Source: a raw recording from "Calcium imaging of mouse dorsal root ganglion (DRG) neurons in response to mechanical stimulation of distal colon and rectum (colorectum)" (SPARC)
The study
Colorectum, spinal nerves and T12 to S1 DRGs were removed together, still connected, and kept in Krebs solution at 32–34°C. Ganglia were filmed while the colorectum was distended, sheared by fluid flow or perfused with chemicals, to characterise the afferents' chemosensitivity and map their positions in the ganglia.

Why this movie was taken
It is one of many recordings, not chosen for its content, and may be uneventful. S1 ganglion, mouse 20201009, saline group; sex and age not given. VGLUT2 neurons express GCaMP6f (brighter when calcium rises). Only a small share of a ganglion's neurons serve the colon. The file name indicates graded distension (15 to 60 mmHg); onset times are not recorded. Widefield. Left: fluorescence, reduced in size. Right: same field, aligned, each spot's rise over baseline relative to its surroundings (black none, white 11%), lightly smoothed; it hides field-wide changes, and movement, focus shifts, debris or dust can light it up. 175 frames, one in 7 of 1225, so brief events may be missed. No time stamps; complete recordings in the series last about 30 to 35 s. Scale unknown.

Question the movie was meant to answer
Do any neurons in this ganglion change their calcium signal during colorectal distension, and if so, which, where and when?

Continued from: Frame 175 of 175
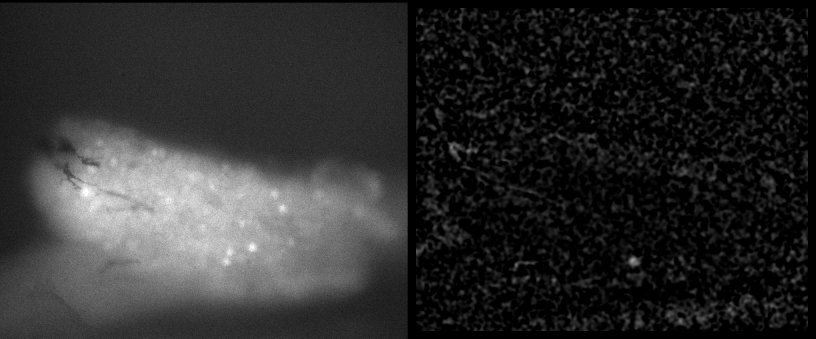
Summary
Sensory neurons in the S1 ganglion send one axon branch to the periphery and one toward the spinal cord. Spikes that invade a soma open calcium channels and brighten GCaMP6f; clearance then dims it. Times assume about 0.2 s per sampled frame.

The ganglion was pulled aside four times, each time further, in frames 8–31, 40–64, 73–96 and 105–129. A second recording of this ganglion moves on the same schedule, and an L1 ganglion from another mouse follows it more faintly from the second pull. Each pull lasts about 25 frames, matching published steps of 15, 30, 45 and 60 mmHg for 5 s (PMC6513768). The pulls therefore probably mark distension, with starts near 1.4, 8, 14 and 21 s. They also refocus the tissue, lighting many somata together with non-neuronal edges.

Most somata otherwise stayed near baseline. A small body beside the dark strand began bright and faded by about 4 s. A small neuron near the strand's end rose at about 3.5 s, stayed high until about 8 s and fell by 11 s; weaker episodes followed near 12, 17.5 and 20 s, and a last one after 26 s ended by 33 s. The lowest soma of the lower cluster was raised at the start, faded by 6 s, rose again near 17.5 s and declined only slowly to the end.

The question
Two neurons convincingly change calcium during the recording, but neither follows the inferred pressure. The one near the strand's end rises over 2 s into the first pull, stays high through the following rest and fades during the second (frames 19–52), with later episodes in frames 86–91, 101–104 and 130–166. The lowest soma was raised before the first pull, faded during it, then rose about 3 s into the third and outlasted the fourth by 9 s (frames 1–30 and 88–175). Spontaneous firing is the likeliest explanation; delayed responses or afterdischarge are not excluded.

The best candidate responder is a faint small body just beyond the lower cluster's brightest cell. It rises by a few percent for about a second in the second, third and fourth pulls (peaks near frames 60, 82, 112 and 124), with no comparable rise in the rests between pulls. That would suit a high-threshold afferent, the commonest colorectal class in S1 in earlier work (PMC6513768), but confidence is low. The narrow-end pair follows tissue shifts, as frames 99 and 106 show; the brighter of its cells dims during the same pulls when focused differently. Pressure itself was not recorded, and responses hidden by defocus or between sampled frames cannot be excluded.

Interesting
1. The lowest soma stays raised for about 17 s, although a single spike's signal clears within 1–2 s in this type of preparation (PMC6513768). This could be sustained spontaneous firing or slow calcium handling. I am confident of the elevation, less of its cause. Simultaneous nerve recording, and blocking conduction between colorectum and ganglion, would separate these.

2. The ganglion moves in four growing steps, so the colorectum probably tugs its nerve in proportion to pressure. The shared schedule makes stimulus locking likely. Such tugging could mimic or mask responses, and might even excite somata mechanically. Synchronised pressure and motion traces, repeated with the nerve slackened, would test it.

3. The small body beside the strand is level for about 1.3 s, then halves in about 1.5 s and does not return when the ganglion does. This favours calcium clearing from an event already under way; confidence is moderate, since debris could have moved. Longer pre-stimulus recordings with a neuronal marker would help.

